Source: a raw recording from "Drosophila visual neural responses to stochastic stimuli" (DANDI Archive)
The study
The authors altered ion channel expression in single cell types of the fly motion-detection circuit to ask how the timing of excitatory and inhibitory inputs relates to the speed tuning of the direction-selective T4 (light-edge) and T5 (dark-edge) cells.

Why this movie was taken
It is one of many recordings made to compare T4/T5 activity between manipulated and control flies. By its label (T4T5_GC6f_SloRNAi) this is a genetic control: a female carrying the slo (slowpoke potassium channel) RNAi transgene with no target cell type. The optic lobe of the living fly was imaged by two-photon microscopy (930 nm); GCaMP6f in T4 and T5 brightens as calcium rises. Left panel: fluorescence. Right panel: dF/F against each pixel's 25th percentile in this clip, from -24.3% (black) to +378.2% (white). Visual stimuli were used in the session, but what was shown and when is not stored. The clip covers 0 to 59.69 s in 195 frames, each averaging 4 raw frames (about 0.31 s, assuming 13 Hz; the series header says 3 Hz, taken to be an error), so faster changes are blurred. It is only the first 780 of 12762 raw frames. Stored frames appear already motion-corrected, which can leave black margins and jumps; stripes or uniform flicker are probably stray stimulus light. Bleaching is uncorrected, scale is not recorded, and orientation may be rotated or mirrored.

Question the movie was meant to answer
Does T4/T5 calcium fluorescence change during the clip in this control fly and, if so, where, when and how?

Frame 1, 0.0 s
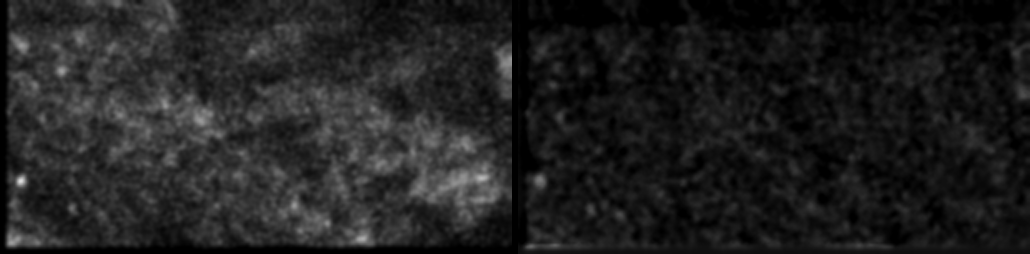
T4 and T5 neurons are where the fly's visual system first computes the direction of motion: T4 dendrites in the medulla read moving light edges, T5 dendrites in the lobula read moving dark edges, and both send axons to the lobula plate, where four layers each carry one preferred direction (PMC7069908). Work on this circuit shows that each cell combines excitatory and inhibitory inputs offset in space and time, so the preferred direction depolarises it and calcium enters through voltage-gated channels. GCaMP6f reports that calcium, with a decay of some hundreds of milliseconds. The study alters channels such as Slowpoke, a calcium-activated potassium channel that helps repolarise neurons, to shift input timing and so speed tuning. In this fly the slo RNAi has no target cell type, so the channel should be normal and the responses serve as a reference.

For now the population is close to rest. Basal GCaMP6f marks a mottled band of neuropil, probably packed T4/T5 terminals or dendrites too fine to separate, while dF/F is low and grainy throughout, with no layer or patch of terminals active together. One small varicosity-like spot at the edge is clearly raised, to more than twice its reference level, but a single frame cannot tell activity from tissue movement there.

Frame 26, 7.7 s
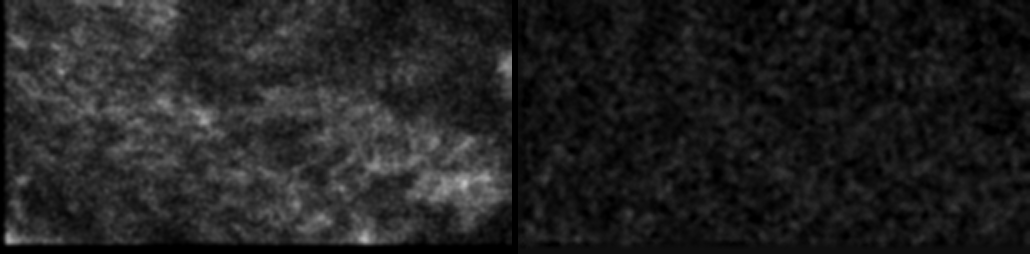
The T4/T5 population stays near rest for these eight seconds: no layer or cluster of terminals brightens together, and dF/F across the neuropil remains at the level of its own flicker. Neurons imaged here are therefore probably receiving no sustained preferred-direction motion, perhaps because the screen was blank or static, though responses that are brief or weak could be lost in the averaging. A small spot that flashes in one frame at 3.1 s is gone in the next, too fast for ordinary GCaMP6f decay, so it is probably noise.

The one lasting change is in the varicosity-like spot noted earlier. It declines gradually rather than in a step: about 130% above the surrounding field at the start, roughly half that from 1.5 to 6.5 s, and still about 25% up at 7.7 s. A single calcium transient should clear far faster with GCaMP6f, so this tail would need continued calcium entry or very slow clearance in one bouton. Bleaching, or a slow settling of focus at the start of the recording, is at least as plausible, because other small puncta also fade over this period. Nothing here yet identifies a visual response.

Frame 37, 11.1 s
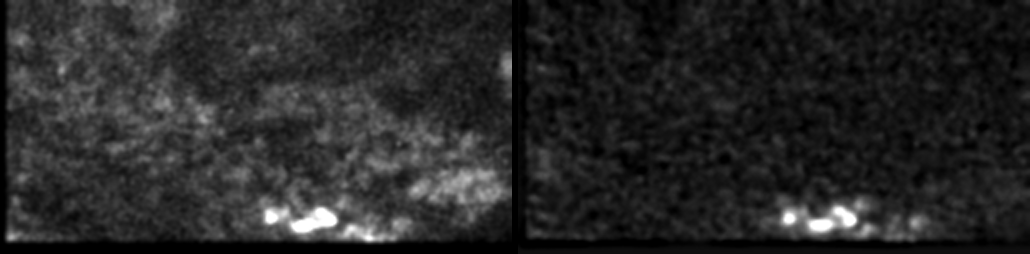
A small group of T4/T5 processes has become strongly active, the first clear calcium response of the clip. The population stays at rest through 10.5 s, and at 10.8 s two spots along one margin of the neuropil are just visible above the flicker. By 11.1 s a short row of varicosity-like spots there has brightened several-fold, with the strongest near the top of the dF/F range and weaker ones beside them. Calcium therefore rose within about 0.3 to 0.6 s, as expected if depolarisation opened voltage-gated channels in several neighbouring processes together. Tissue movement is an unlikely cause, because the surrounding neuropil keeps its texture and stays at baseline.

From about 9 s the background has also been creeping up by a few percent, evenly over the field. That is probably stray light from a brightening screen rather than calcium, so a light edge may be entering view.

T4/T5 cells are arranged retinotopically and by preferred direction, so this row probably belongs to cells that view the same small part of the scene, with their neighbours not yet reached or not preferring the motion. Spontaneous activity remains possible, and T4 cannot be told from T5.

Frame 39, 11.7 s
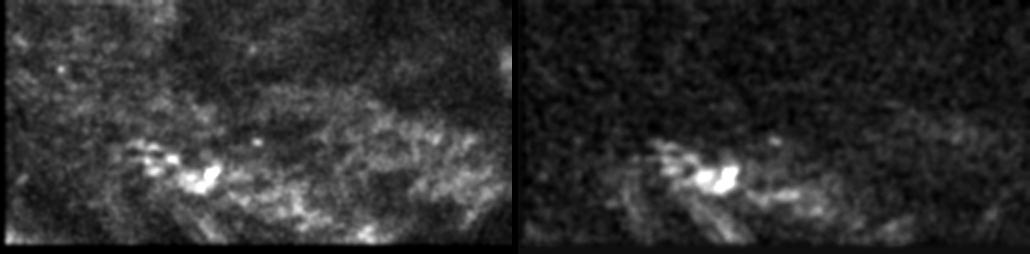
T4/T5 activity is now travelling through the neuropil, with neighbouring processes switching on in sequence. The row active at 11.1 s grows by 11.4 s into a strong, continuous strip, and a separate cluster lights up ahead of it. By 11.7 s that cluster and processes beyond it carry the peak, while the first ones have fallen to about a third of their peak, so the activity leads away from the margin into the neuropil.

Retinotopic T4/T5 cells would produce this if an edge crossed their receptive fields one after another, each cell firing briefly as it passed. The rapid fall behind the front suggests that calcium entry ends soon after. A spontaneous wave is possible, but less likely.

Slender oblique processes beside the active cluster also brighten, probably axons or neurites carrying the same depolarisation. A fainter rise well to one side shifts away from the margin over the same frames, so it is probably a weakly driven flank of the same front, although the tissue moves slightly at 11.4 s.

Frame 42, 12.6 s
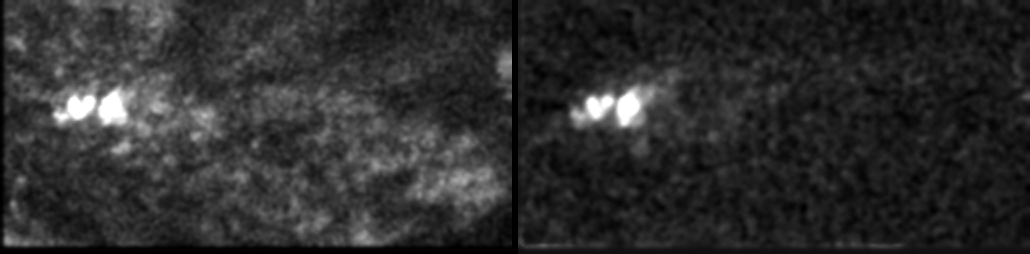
The sweep of T4/T5 activity continues in the same direction as a narrow front, handing on from one group of processes to the next at a fairly steady pace. The peak cluster of 11.7 s has roughly halved by 12.0 s and is nearly gone by 12.3 s, while its weakly active neighbours ahead become the strongest at 12.0 s. By 12.3 s activity is split among several separate varicosity-like spots further along, and by 12.6 s two compact groups near that end dominate.

Each site is thus strongly active for only about 0.3 to 0.6 s, as expected if an edge briefly depolarises each retinotopic column and calcium entry then stops. Repolarising potassium currents, probably including the intact Slowpoke, could help end it. The steady pace favours a moving stimulus over a spontaneous wave, without proving it.

The oblique neurites and an isolated varicosity beside the path go quiet by 12.3 s. The faint flank to one side also subsides, so it was as transient as the main front.

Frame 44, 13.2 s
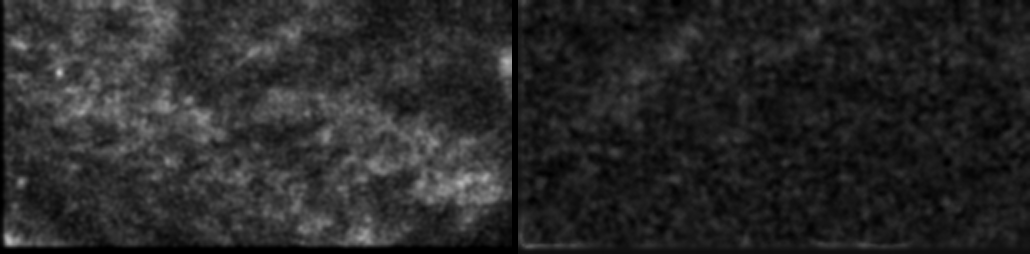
The sweep of T4/T5 activity ends here, and the population returns to rest. The two groups that dominated at 12.6 s drop steeply by 12.9 s, breaking up into a handful of small varicosity-like spots, with a few weaker ones alongside. By 13.2 s they are almost at baseline. Calcium entry has probably stopped, leaving pumps and buffers to clear the remainder. The peak is clipped at the top of the dF/F range, so the decay rate cannot be read exactly, but clearance within about 0.6 s fits a brief input better than a sustained one.

The front does not stop dead. A weak oblique band just ahead of the last groups rises at 12.9 s, and its far end peaks at 13.2 s, about 25% above the field, in the order the sweep would reach it. These are probably weakly driven processes or neurites at the far end of the path. From first appearance to this last trace, the sequence lasted about 2.4 s. An edge leaving the screen, or the next retinotopic columns lying outside the imaged plane, would explain the end.

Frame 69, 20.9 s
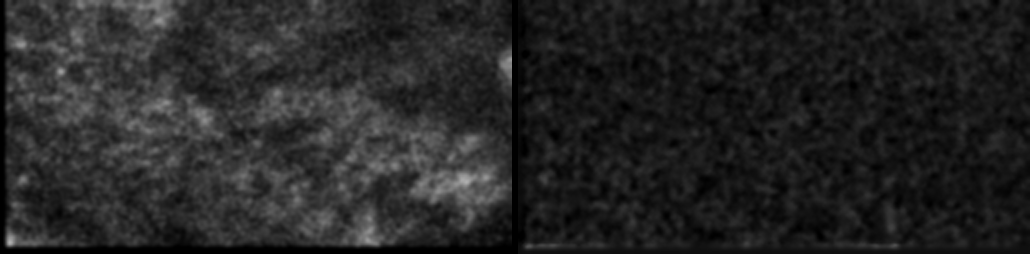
The T4/T5 population is back at rest and stays there for almost eight seconds, with no group of processes standing out and basal GCaMP6f showing the same texture as before the sweep. The oblique band ahead of the front is gone by 13.5 s. Calcium has therefore been cleared without a visible afterdischarge or rebound. The cells probably receive no preferred-direction motion now, although motion in a direction these processes do not prefer would look the same. Another two-second sweep should have been noticed, but a single brief transient might not.

The background has not returned to where it was. It sits about 6% higher than before the sweep, by nearly the same amount in dim and bright tissue, which points to a brighter screen rather than tonic calcium. If so, the sweep accompanied a light edge that left the screen bright, and T4 cells are the likelier source.

At 20.9 s a small process at the neuropil margin is faintly raised. This could be the start of new activity, but movement near the frame's edge is equally likely.

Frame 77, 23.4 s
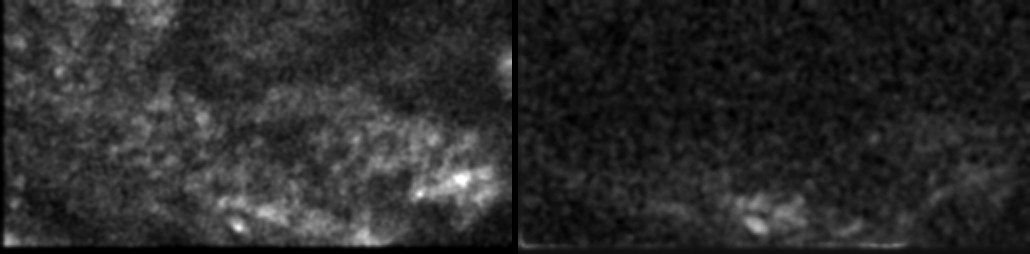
A second wave of T4/T5 activity has begun, again starting at the neuropil margin. The population rests through 22.5 s, a faint spot appears there at 22.8 s, and by 23.1 s a compact group of processes is strongly active. By 23.4 s it has dropped to a faint glow while a separate cluster further along has lit up, with an oval varicosity as its brightest point. This hand-off within about 0.3 s is what retinotopic neighbours would show as an edge crossed their receptive fields in turn. Its onset 12.0 s after the first sweep suggests a repeated stimulus, which makes spontaneous activity less likely, though two events cannot establish a rhythm.

Weaker activity extends on both sides of the cluster by 23.4 s, including a patch with high basal GCaMP6f, and forms one shallow curve with it. This is probably a long front, strong in the middle and weak at its flanks, rather than activity left behind.

The even background, raised since the first sweep, has been falling since about 21 s. If it is screen light, this edge is a dark one, which would favour T5. The raised process at 20.9 s was gone by 21.2 s, so it was not the start of this response.

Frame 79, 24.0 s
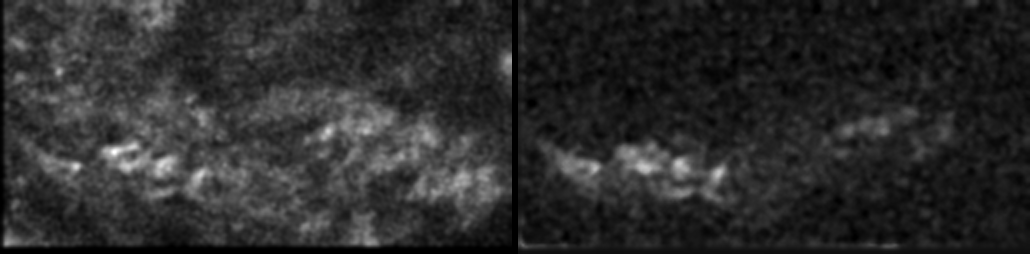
The T4/T5 wave is moving on and now involves more of the neuropil at once. By 23.7 s the oval varicosity has dimmed sharply and calcium has risen in a long strip of processes reaching well beyond it. By 24.0 s the rear of that strip is back near baseline, while several compact groups further from the margin carry the peak. Calcium entry at each site thus again seems brief, as for an edge crossing successive retinotopic columns.

The strip is better read as an elongated front than as a chain firing end to end. An oblique process at its far end lights up at 23.7 s with the rest and is still bright at 24.0 s, so it may be a neurite, or belong to a subtype with different timing.

The weak activity on the opposite flank advances in step: one spot peaks at 23.7 s and its neighbour further from the margin at 24.0 s. This ordered hand-off favours real calcium signals over tissue movement. The flank probably holds T4/T5 processes on the same edge that are more weakly driven or less well in focus.

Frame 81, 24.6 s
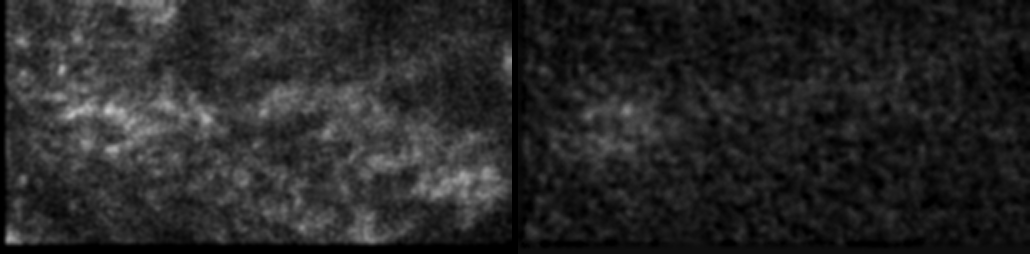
The second wave of T4/T5 activity is finishing, and the population falls back almost to rest. At 24.3 s the rear groups are already quiet and the peak sits in one varicosity-like spot and a smaller neighbour nearer the leading end. By 24.6 s these too have dropped to a faint glow. Calcium was thus cleared within about 0.3 s of the last strong response, which suggests that entry stopped abruptly, as after an edge passes. The wave has lasted nearly 2 s from its faint start, close to the first.

The oblique process at the end of the front resolves at 24.3 s into thin parallel strands, which supports my guess of neurites, and is gone by 24.6 s. The opposite flank makes one more weak step at 24.3 s and then fades.

A diffuse glow deeper in the neuropil appears at 24.3 s and grows by 24.6 s while everything behind it dims. Its place ahead of the last bright spots makes it the front's next and weakest stage, probably poorly driven or out-of-focus T4/T5 processes. The wave has run away from the margin through much of the first sweep's territory, yet its bright varicosities mostly lie between those of the first, so different cells probably carried it.

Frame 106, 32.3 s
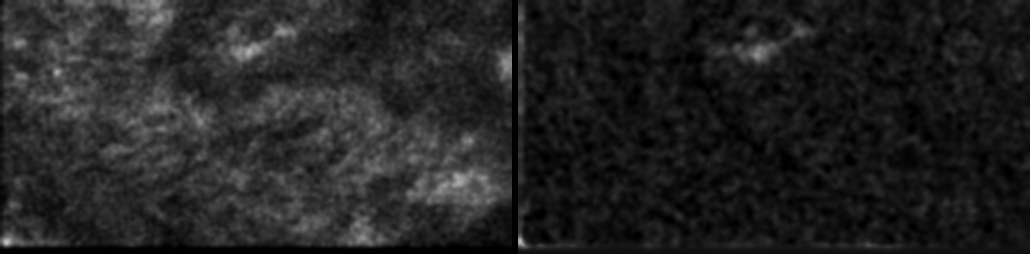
The T4/T5 population settles back to rest for about six seconds, then a new site becomes active. The diffuse glow deeper in the neuropil, the last stage of the second wave, peaks at 24.9 s, halves by about 25.5 s and is gone by 26.5 s, a slower fade than at the strong sites, as if several weakly driven processes overlapped in it. From 27.1 to 31.1 s dF/F shows only its grainy flicker, so the wave leaves no afterdischarge. The even background has also dropped, to below its level before the first sweep, as it would if a dark edge had left the screen dark.

By 32.3 s a short, oblique chain of varicosity-like spots has lit up in previously dim neuropil, clearly above baseline but short of the strongest earlier peaks. One branched process or several neighbours have probably depolarised, perhaps as a moving edge enters their receptive fields. The frame margins hint at slight movement, but the chain is new against otherwise unchanged texture, which favours calcium entry.

Onset comes about 9.5 s after the second wave began, rather than 12 s, so either the stimulus interval differs or this site is reached early. The chain lies on the far side of the neuropil from the margin where both earlier waves started. Whether the activity will travel cannot yet be told.

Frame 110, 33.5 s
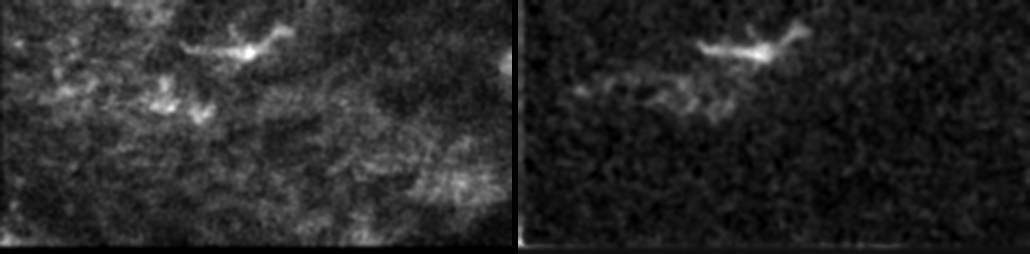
One branched T4/T5 neurite, or a few tightly bundled ones, is holding high calcium in place rather than passing activity on. The chain of 32.3 s brightens steeply by 32.6 s into a connected process with a swollen varicosity, an oblique arm and a thinner arm whose far end catches up by 32.9 s. The process keeps its shape, the oblique arm peaks at 33.2 s and has lost about a third of its signal by 33.5 s. The earlier sweeps left each site within about 0.6 s, so calcium entry here is probably prolonged by sustained or repeated depolarisation, although slow clearance could contribute. Spontaneous activity of one cell could do this. But the even background began to climb again from about 31 s, as it did before the first sweep, so an early and unusually long response to a new light edge is at least as likely.

At 33.5 s a separate, broader group brightens moderately within one frame, including two compact spots with high basal GCaMP6f. It lies close to where the first two waves ended. This spread-out onset, nearly 11 s after the second wave began, may be a new visual response in other T4/T5 processes.

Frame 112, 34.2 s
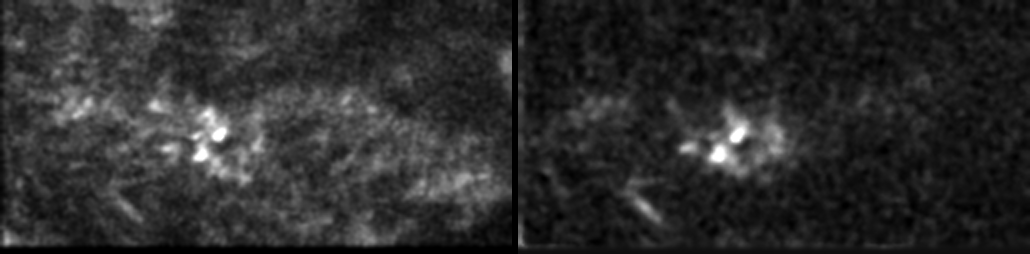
A third wave of T4/T5 activity is under way, this time starting deep in the neuropil, where the first two ended, and heading toward the margin where they began. The group that rose at 33.5 s becomes strongly active by 33.8 s, with two compact peaks and a weaker patch to one side. By 34.2 s those peaks have dimmed in place and two other varicosity-like spots slightly closer to the margin carry the maximum, with a diffuse arc beside them. Because the fading spots keep their positions, this is a hand-off of calcium between processes, not a tissue shift. An edge crossing successive receptive fields the opposite way would explain both the starting place and the reversed order. It would recruit cells of another subtype, with the opposite preferred direction.

The branched neurite loses most of its signal by 33.8 s and is at baseline by 34.2 s. It can therefore clear calcium quickly, so its earlier plateau probably needed continued entry. It lies on the entry side of this wave's path, which fits an early response to the same edge.

A separate forked, oblique neurite, well off the wave's path, begins to brighten at 33.8 s and strengthens by 34.2 s, perhaps an axon of cells driven by the same stimulus.

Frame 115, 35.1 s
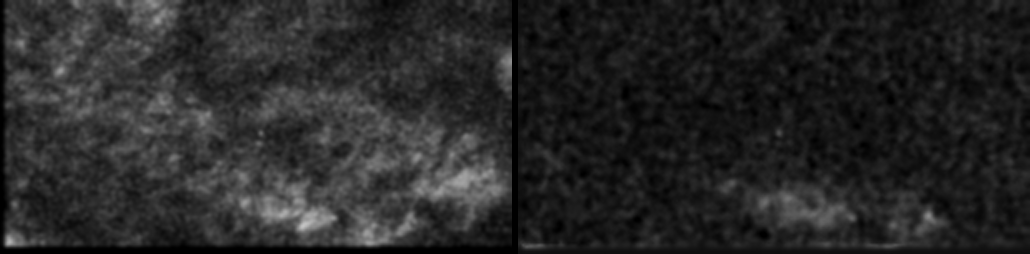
The third wave of T4/T5 activity passes its peak and nearly dies out, still moving toward the margin, back along the path of the first sweep in reverse. By 34.5 s the two spots that led at 34.2 s have gone and a strong, knotted group with a short chain ahead of it takes over. This is the same brief hand-off as before, as expected if an edge crosses successive receptive fields. The diffuse arc fades instead of becoming the next peak, so the front does not simply follow the first weak activity.

Although the two waves share much of their territory, the bright varicosities of this one do not coincide with those of the first. Different T4/T5 cells therefore seem to serve the two directions within the same stretch of neuropil, which is what direction-selective subtypes should show.

By 34.8 s the group and chain have dimmed in place, with weaker signal spreading beyond them. By 35.1 s only a faint, diffuse patch further along and a small spot well ahead remain. These processes are probably weakly driven or partly out of focus, although slight tissue movement could contribute near the margin.

The forked neurite is nearly silent by 34.5 s. Its brief activity during the wave fits a shared stimulus, without proving one.

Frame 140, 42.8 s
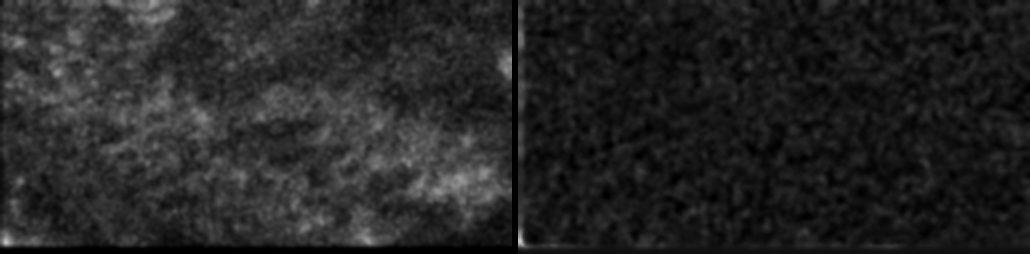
The third wave of T4/T5 activity makes one last hand-off, and the population then rests to the end of this interval. At 35.4 s the diffuse patch has given way to a short row of varicosity-like spots at the neuropil margin, where the first two waves began, and by 35.7 s the row is at baseline. The wave thus crossed the neuropil from depth to margin in about 2 s, the reverse of the earlier two. A small spot at the frame's edge, well off this path, glows weakly from 35.4 to 36.6 s, which could be a late bouton or slight movement.

No afterdischarge follows, and the branched neurite that held high calcium before this wave does not reactivate, so its plateau has not visibly recurred. Another wave should have been noticed, but a single brief transient could be missed. The even background stays about 6% higher than before this wave, as after the first and unlike after the second. If that is screen light, first and third waves were driven by light edges moving in opposite directions, so T4 is the likelier source of both.

At 42.8 s a thin, curved process near the margin is barely above the flicker, more likely a tissue shift than activity. Earlier waves began about 11 to 12 s apart, so this silence does not yet break the pattern.

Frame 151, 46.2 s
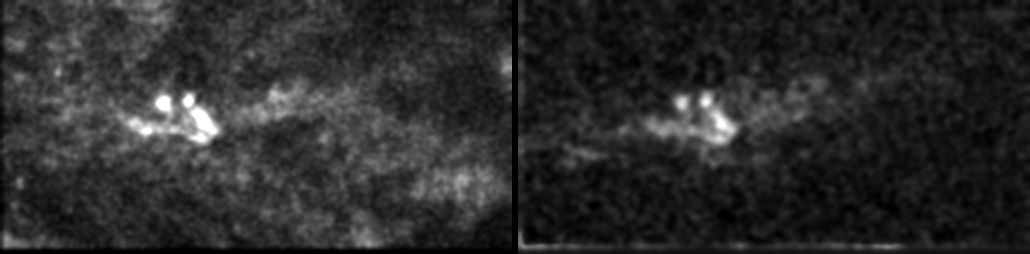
A fourth bout of T4/T5 activity has begun, again entering from the deep side of the neuropil. The population stays at rest through 44.9 s. A coherent patch deep in the neuropil, near where the branched neurite lay, then rises to about 60% by 45.5 s. By 45.8 s it has gone quiet and a compact group closer to the margin is strongly active, and by 46.2 s that group peaks, with two round, bouton-like spots beside an angled process near the top of the dF/F range. Calcium in the group rose within about 0.3 s. The basal texture elsewhere holds, which argues against tissue movement.

A weaker band extends from the group in both directions along the neuropil and has itself shifted toward the margin since 45.8 s. It is probably the front itself, a row of retinotopic columns crossed together by one elongated edge that drives the central group best. Its direction is that of the third wave.

Onset about 12 s after the third wave's first travelling group, following intervals of about 12 and 11 s, favours recurring visual stimulation.

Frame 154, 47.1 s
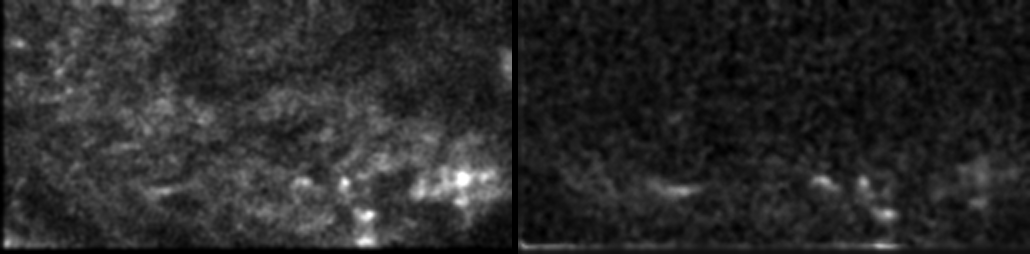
The fourth wave of T4/T5 activity continues to travel, advancing broadside toward the neuropil margin as a long, uneven front. By 46.5 s the bouton-like spots and angled process have dimmed sharply in place while a strip nearer the margin lights up. That strip holds to 46.8 s and is back near baseline by 47.1 s, when several separate varicosity-like spots closer to the margin and a patch with high basal GCaMP6f become active. The patch's modest dF/F partly reflects its high baseline.

This is the second wave run backwards: the same kind of elongated front, now moving toward the margin instead of away from it. The even background, raised since the third wave, is unchanged until the front is well advanced, but if it now falls as it did around the second wave, dark edges moving in opposite directions would account for the pair.

The front does not respond evenly. Later groups are weaker than the first, and a slender process lit at 46.8 s remains active at 47.1 s while the strip beside it goes quiet. Differences in direction preference, input strength or focus could explain this.

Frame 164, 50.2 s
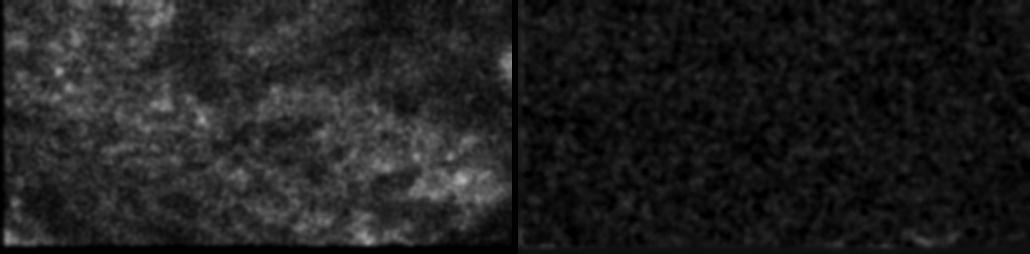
The fourth wave of T4/T5 activity ends here, and the population returns to rest. The separate varicosity-like spots fall to baseline by 47.4 s and the slender process by 47.7 s, while the patch with high basal GCaMP6f drops back to its usual brightness. Its signal at 47.1 s was therefore mostly added calcium, and the slender process held no lasting plateau like that of the branched neurite.

At 47.4 s a weak arc lights between that patch and the neuropil margin, and by 47.7 s only a faint glow right at the margin remains, gone by 48.0 s. The order continues the front's direction, so these are probably the last weakly driven processes as it leaves the imaged field, though a slight tissue shift at the frame's edge could contribute. The wave lasted about 2 s from its deep onset, like the previous three.

No rebound or afterdischarge is visible to 50.2 s, which suggests that calcium entry stopped with the drive. The even background falls by several percent between 47 and 50 s, as it did around the second wave, so this wave too probably accompanied a dark edge, favouring T5. The small raised curve at the margin at 50.2 s is probably movement.

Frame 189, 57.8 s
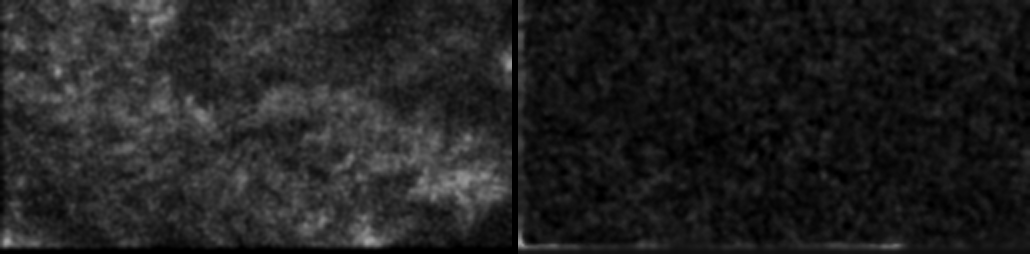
The T4/T5 population stays at rest after its fourth wave, with no group of processes rising above the flicker to 57.8 s. Calcium entry therefore seems to stay shut off between bouts, with no delayed rebound, and the branched neurite does not repeat its plateau. The cells are probably receiving no effective preferred-direction motion, although motion they do not prefer would look the same. A single short transient could have been missed.

Basal GCaMP6f keeps its overall pattern, while fine puncta sharpen and soften slightly, more likely from small focus shifts than from activity. The even background stays at its lowest until about 56 s, as expected of a dark screen, and then begins a slow climb like the one that preceded the first sweep. A new light edge may be entering view before any imaged cell responds. The raised curve at 50.2 s is gone by 51.4 s, and the bright rim that comes and goes is a motion-correction edge, not calcium.

Earlier waves began about 11 to 12 s apart, and the fourth began about 12.5 s ago, so this silence does not yet argue against recurring stimulation.

